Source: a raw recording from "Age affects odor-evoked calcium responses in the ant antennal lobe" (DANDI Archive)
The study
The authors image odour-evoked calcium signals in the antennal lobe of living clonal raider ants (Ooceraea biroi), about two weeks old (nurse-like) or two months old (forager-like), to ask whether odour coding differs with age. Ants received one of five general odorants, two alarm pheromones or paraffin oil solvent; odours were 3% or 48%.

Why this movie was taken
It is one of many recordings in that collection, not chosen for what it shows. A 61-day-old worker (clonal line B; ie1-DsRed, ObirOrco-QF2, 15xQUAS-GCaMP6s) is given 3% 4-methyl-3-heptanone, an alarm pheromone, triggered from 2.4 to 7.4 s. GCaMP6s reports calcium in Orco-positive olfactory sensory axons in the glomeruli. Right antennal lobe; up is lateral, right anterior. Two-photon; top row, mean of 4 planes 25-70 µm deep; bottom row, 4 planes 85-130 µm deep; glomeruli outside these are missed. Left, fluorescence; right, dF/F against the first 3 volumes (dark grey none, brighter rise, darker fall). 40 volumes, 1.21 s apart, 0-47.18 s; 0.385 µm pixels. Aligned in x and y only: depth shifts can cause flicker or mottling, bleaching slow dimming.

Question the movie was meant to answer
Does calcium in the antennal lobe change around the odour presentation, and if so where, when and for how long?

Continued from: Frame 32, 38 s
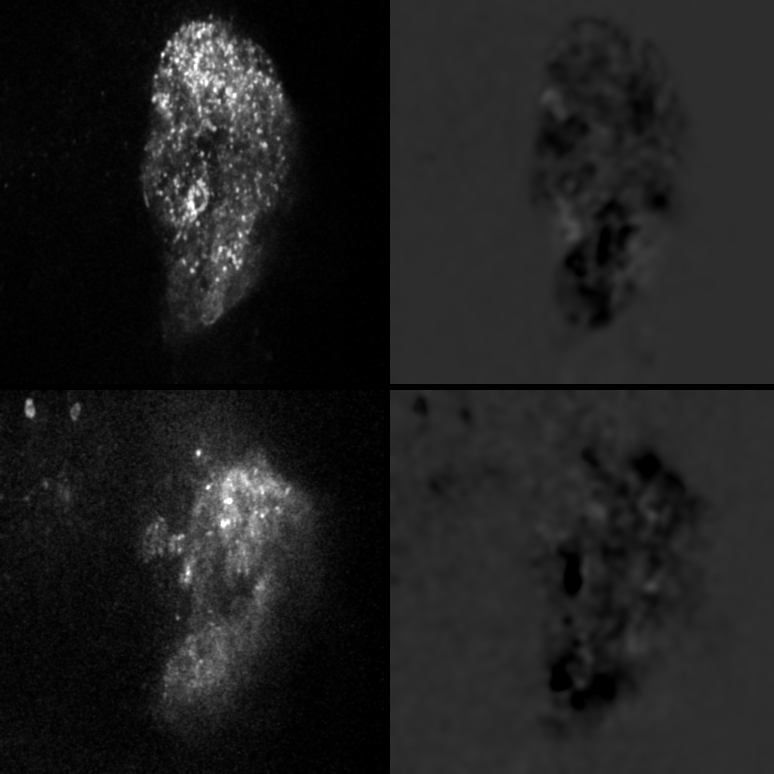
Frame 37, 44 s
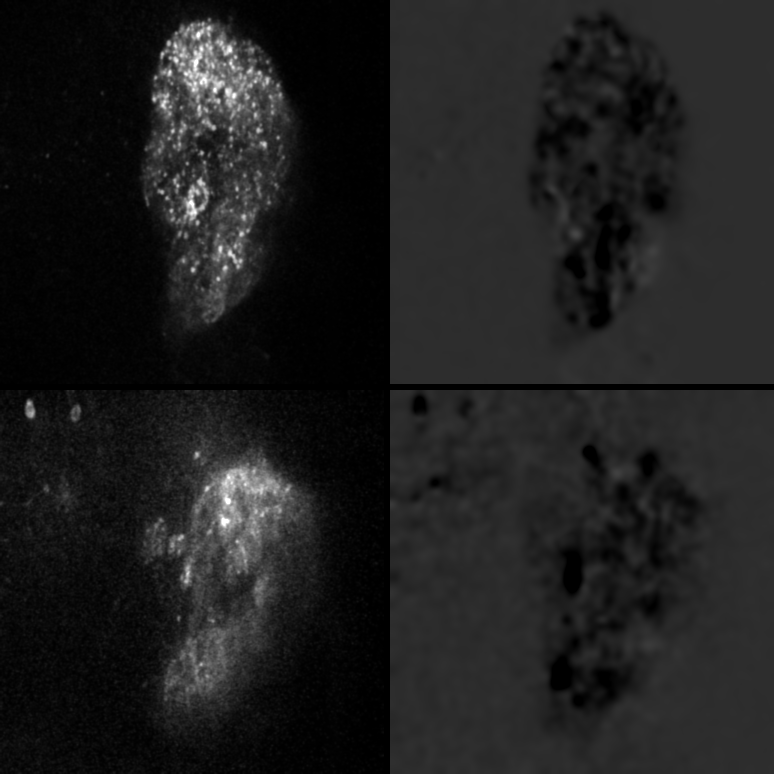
The deep anterior glomerulus probably carries little raised calcium by now, more than 30 s after the trigger ended, whereas the posterolateral superficial one still shows about half its earlier rise until 42 s. The best test comes at 40-41 s, when the deep medial dark patch shrinks most and the superficial mottling is mild. The deep anterior glomerulus is then only a faint trace, despite the tissue lying closer to its starting depth. That strengthens the case for real calcium clearance from its axons, although its time course remains unmeasured. The posterolateral superficial glomerulus is 11-15% above baseline at 39-42 s in its original place, the brightest compact spot in the superficial lobe. Its axons may still be firing or clearing calcium slowly, although lasting displacement could contribute.

The deep medial patch then returns at 42 s, and at 44 s dark speckle spreads abruptly, most clearly in the superficial lobe, while the spot and trace are lost. Bleaching would be gradual, so another movement is more likely than lobe-wide inhibition of the axons. The deep posterior border stays dark throughout, suggesting lasting displacement there, perhaps with some bleaching. No new glomerulus shows a sustained rise.

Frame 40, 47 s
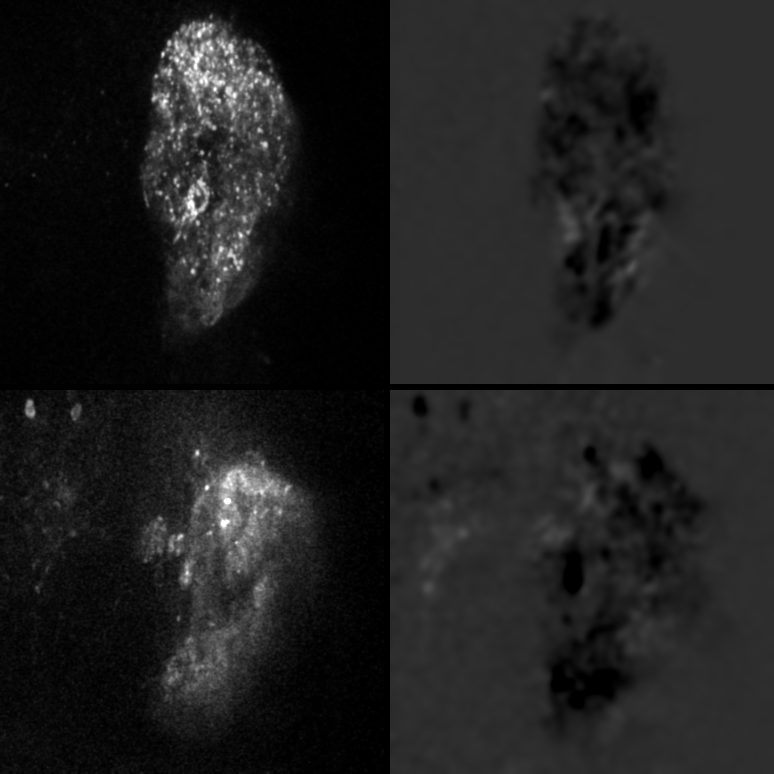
The sensory axons show no clear new odour input as the recording ends about 40 s after the trigger stopped; tissue movement still dominates. The deep medial neuropil is solidly dark at 45 s, breaks up at 46 s and darkens again at 47 s, while superficial dark speckle eases, returns and eases. Calcium clearance or bleaching would not reverse this way, so the lobe is probably still shifting in depth.

At 46 s a faint arc of labelled puncta appears outside the lobe, posterior to it, and persists at 47 s, as the cluster beside the deep posterior border brightens slightly. The arc matches a fine strand newly visible in the fluorescence, so labelled processes have probably moved into the sampled planes, although activity in them cannot be excluded.

The deep anterior glomerulus gives only a faint, diffuse signal and the posterolateral superficial one is not distinct. Sparse input to these two glomeruli, clearest at 6-11 s, therefore remains the best-supported response; its true duration cannot be measured.

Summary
Olfactory neurons sharing a receptor converge on glomeruli, where spike-driven calcium entry releases transmitter. GCaMP6s in Orco-positive axons therefore reports input to the antennal lobe, not its output. At rest, the axons showed nearly flat dF/F. By 5 s, about 2.4 s after the pheromone trigger began, two glomerulus-sized places brightened: one superficial and posterolateral, one deep and anterior. Both strengthened by 7 s and held to 11 s, at about 25% and 40% above baseline, then dropped together at 12 s. From 4 s the lobe also moved. Depth shifts probably produced much of that drop, the dark medial neuropil and the diffuse central brightening, and a brief jerk at 24 s largely reversed by 25 s. The two spots reappeared during calmer moments, together at 19 s. The deep one was near baseline by 34-42 s, suggesting calcium clearance, while the superficial one kept about half its rise in calm volumes until 42 s. Movement continued to 47 s without clear new input.

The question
The movie answers this partly. Calcium probably rises in axons of two glomeruli after odour onset, most convincingly at 6-11 s, because the spots stay in place while nearby tissue shifts. Their return at 19 s, when the superficial lobe is calmest, supports this. Another recording of the same ant with the same odour shows both places brightening again, which strengthens the case. Raised calcium probably outlasts the trigger in both, but its end cannot be timed: depth changes repeatedly hide the spots and could mimic part of the small later signals. Other weak responses may be hidden by mottling or lie outside the sampled planes. When this ant received 3% isopropanol, the superficial place changed much less, but the deep place also brightened during the pulse, so a preference for the pheromone is more plausible in the superficial glomerulus than in the deep one. Single trials without a solvent control cannot settle this, and an age effect cannot be judged.

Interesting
1. The superficial glomerulus may keep raised calcium for 30 s or more after the trigger, longer than the deep one. Lingering odour, continued receptor firing or slow clearance could explain this. The repeat recording also shows a rise there that lasts beyond 30 s, but a weak late rise after isopropanol means depth drift may contribute, so my confidence is moderate. Simultaneous odour-concentration measurement, antennal recordings and motion-corrected volumetric imaging would separate these.

2. The lobe's movement begins about 1.2 s after the trigger, then recurs, with a jerk of about 3 µm and recoil at 24-25 s. Muscle contraction is plausible. Similar jerks occur at other times in the repeat recording and after isopropanol, so they are neither specific to the alarm odour nor locked to it; spontaneous movement is likely, although alarm-related arousal could add to it. I am confident of movement, not of its cause. Muscle recordings or video during pheromone, solvent and blank trials would test it.

3. Two bright, cell-like bodies lie outside the deep lobe, a fine branched process posterior to the superficial lobe brightens from 5 s and fades by 17 s, and a fine strand of puncta appears beside the deep lobe at 46-47 s. They could be reporter-expressing non-sensory cells and processes, or DsRed bleed-through or autofluorescence. The branched process appears with the odour response, but also with the movement, so calcium in it is unproven. I am unsure of their identity. Staining for GCaMP, Orco and neuronal or glial markers, with separate DsRed imaging, would identify them.

